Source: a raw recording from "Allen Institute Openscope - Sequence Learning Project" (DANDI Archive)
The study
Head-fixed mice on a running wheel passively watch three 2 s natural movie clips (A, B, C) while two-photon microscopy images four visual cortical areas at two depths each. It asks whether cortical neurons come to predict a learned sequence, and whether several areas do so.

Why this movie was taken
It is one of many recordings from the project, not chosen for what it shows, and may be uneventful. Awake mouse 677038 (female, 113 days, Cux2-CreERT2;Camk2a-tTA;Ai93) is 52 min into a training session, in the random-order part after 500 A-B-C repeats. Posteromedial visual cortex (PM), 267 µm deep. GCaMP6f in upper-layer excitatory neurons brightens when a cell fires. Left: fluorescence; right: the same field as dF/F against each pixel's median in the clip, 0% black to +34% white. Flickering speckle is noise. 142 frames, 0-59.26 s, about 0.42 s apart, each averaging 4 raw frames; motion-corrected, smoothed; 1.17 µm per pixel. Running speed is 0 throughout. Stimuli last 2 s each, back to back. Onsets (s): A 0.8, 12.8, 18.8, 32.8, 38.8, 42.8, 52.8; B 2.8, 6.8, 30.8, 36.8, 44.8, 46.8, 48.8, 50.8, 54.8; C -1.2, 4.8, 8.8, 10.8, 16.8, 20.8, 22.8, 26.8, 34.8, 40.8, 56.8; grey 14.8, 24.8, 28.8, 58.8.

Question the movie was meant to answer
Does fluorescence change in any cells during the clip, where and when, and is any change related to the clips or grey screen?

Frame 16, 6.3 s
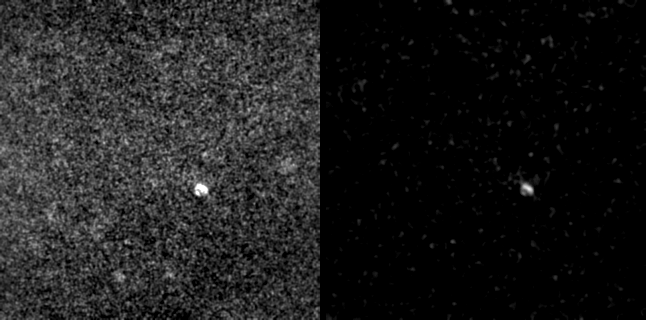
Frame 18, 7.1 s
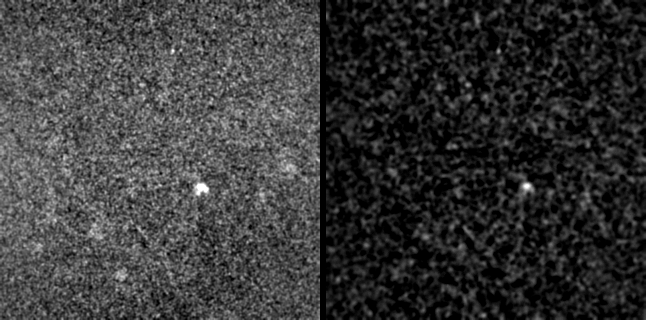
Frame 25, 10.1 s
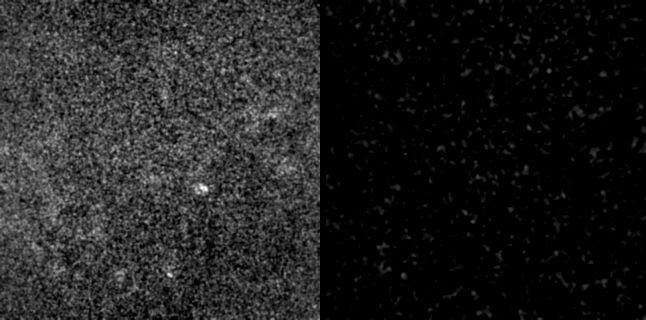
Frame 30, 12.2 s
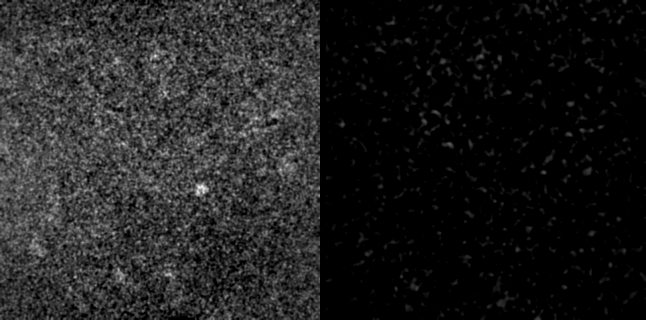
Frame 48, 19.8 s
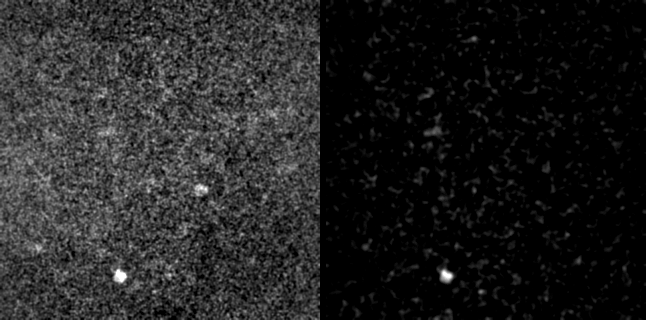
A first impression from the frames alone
A cell whose two C-onset events fall in the only two complete A-B-C triplets. The onset list contains only two full trained triplets, at 0.8-6.8 s and 52.8-58.8 s. The same soma rises around C's onset in both: weakly at 4.6-5.0 s and strongly at 57.2 s. It gives no clear C-onset burst in the other Cs, including the C after B at 8.8 s, where that B followed C. The first event begins just before C, when C would be expected. Its only other event, 12.6-13.0 s, spans the C-to-A change, which is also a trained transition. This would fit a sequence-context or predictive signal, the subject of the study. It rests on two events of unequal size, chosen afterwards from many cells, and most C-to-A changes gave nothing, so coincidence is quite possible.

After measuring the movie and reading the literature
No evidence this cell predicts the learned sequence
One visual-cortex cell flashed at clip C in both (2 of 2) chance repeats of the trained A-B-C order, but ignored the only A-B-C repeat three days later and flashed near other clip changes, so sequence prediction is not supported.

First the limit: the decisive test, C after A-B against C after other pairs over the whole session, cannot be run on these excerpts. The one out-of-sample test available went against the sequence reading, with little power.

The soma near the left edge is real and is one cell. Its footprint keeps the same centre in every strong event, and no frame shift or repeated frame accounts for it. It brightened by 13% at 5.04 s, 11% at 12.6-13.0 s and at least 22% at 57.16 s. Both C onsets that complete A-B-C carry an event (2 of 2), and the other eight carry none. The first reader's description stands, with one correction: a weaker event at 18.5-18.9 s falls on another C-to-A change.

The interpretation is weaker. Shuffling traces in time gives some cell among 33 ROIs hitting both A-B-C windows in 3-5% of cases, and some repeated three-clip pattern in 17-26%. In its favour, all four changes hit in this movie are trained pairs, where 10 of 29 are trained.

rec_16014723 images the same PM field three days later. The fields align (correlation 0.87) and the same soma is visible. A-B-C gave 0 of 1, C after other-B 0 of 3, C-to-A 0 of 3, and grey in place of C 0 of 1. Four of its six events there follow untrained pairs. But all six come after 34 s, and the A-B-C came at 2.8 s, so the miss is weak evidence. The C-to-A misses at 44.8 and 50.8 s are better evidence.

A looser pattern is that 10 of 11 events over the two movies lie near some clip change. This is provisional: a block shuffle gives p 0.055 and 0.040, with 0.006 across movies, and 7 of 33 matched ROIs pass the same cross-movie test, so residual stimulus-locked light may contribute. Only 10 of 58 changes carry an event. I therefore give a clip-change bias 45% and plain chance 43%. What drives the events is untested; no eye data are shown.

Averaging four raw frames blurs timing by about 0.4 s, so the weak rise at 4.62 s does not establish anticipation. Choosing a 59 s excerpt can itself yield a 2-of-2 match.

The record gives aims but no results, and no paper from this dandiset was found. The nearest opened paper, PMC10849505, reports onset- and transition-biased activity in V1 after sequence training, with no significant substitution error. PMC8397750 reports sparse, stochastic responses to natural movies. This cell adds nothing established beyond them.

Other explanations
1. Sequence-context response to C after A-B. For: 2 of 2 here against 0 of 8 other Cs; p 0.02 among pairs of Cs, before allowing for choice of cell and pattern. Against: the comparable 12.6-13.0 s event, 0 of 1 three days later, choice after the fact. About 5%.
2. Response to trained pairs (B-C, C-A). For: 4 of 4 changes hit here are trained pairs. Against: three days later 2 of 6, with 0 of 3 C-A (two after 34 s, when the cell was active) and 0 of 4 B-C. About 5%.
3. Anticipation of C. For: frame 12 (4.62 s) has z 3.0 before the 4.8 s onset. Against: each frame averages four raw frames over about 0.4 s and the time convention is not given, so it may include the onset; frame 136 (56.74 s) shows no rise; nothing at 36.8 s in the later movie. About 1%.
4. Plain chance bursts. For: few events, post-hoc choice, B-B-B coincidences, weak block-shuffle tests. Against: clustering near onsets in both movies. About 43%, counted inside the best explanation.
5. Eye movements, pupil or arousal at scene changes. No eye data shown; wheel speed 0. Untested.
6. Artefact. Motion and two cells are excluded. Averaging four raw frames blurs timing by about 0.4 s and cannot make a cell-shaped event, but it can hide which side of an onset an event began. Taking a 59 s excerpt of a long session can by itself produce a 2-of-2 coincidence. Display clipping lowers the 57.16 s peak. Bleed-through from a paired plane is untested. Under 2%.

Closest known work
PMC10849505 (passages opened; V1 layer 2/3, trained ABCD gratings against ABBD and ACBD). Same: passive mice, two-photon, learned visual sequence, C in or out of trained order. It reports no significant substitution error, elevated activity at an omitted element, and after training more cells active at onset or just before the next transition. Differs: 250 ms gratings, V1, many trials; here one PM cell, 2 s clips.
PMC8397750 (passages opened): V1 layer 2/3 responses to repeated natural movies are sparse, temporally precise but stochastic episodes with gain unstable over weeks. Same: sparse, variable events. Differs: V1, GCaMP6s, no sequence training.
Abstracts only, not opened: PMC12803279, PMC9981605 and PMC10860604, on context and expectation in mouse visual cortex.
What is left as new: nothing established, only an unreplicated two-event coincidence in one cell.

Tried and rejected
Different cells for the events (rejected). Motion or repeated frames (rejected). Stimulus-locked light: present at about 3-5% field-wide, too small and not local for the events, but it may feed the clip-phase statistic. Field-wide preference for C after A-B: mean difference over 33 ROIs 0.055, median -0.13, this cell the outlier at 4.78. In rec_16014647 (V1, one triplet, 80 ROIs) the median was -0.22 while single ROIs reached 7.4, so large one-trial differences arise readily. rec_16015318 and rec_16015424 hold no A-B-C triplet; rec_16015420 is fixed order. Field-wide clip-phase locking of events: none (R 0.11, 0.15, 0.11); ROIs with at least four events and R above 0.7 were 1 of 5 and 3 of 10. My first draft gave a clip-change bias 70%; block shuffling and the 33-ROI control made me lower it to 45%.

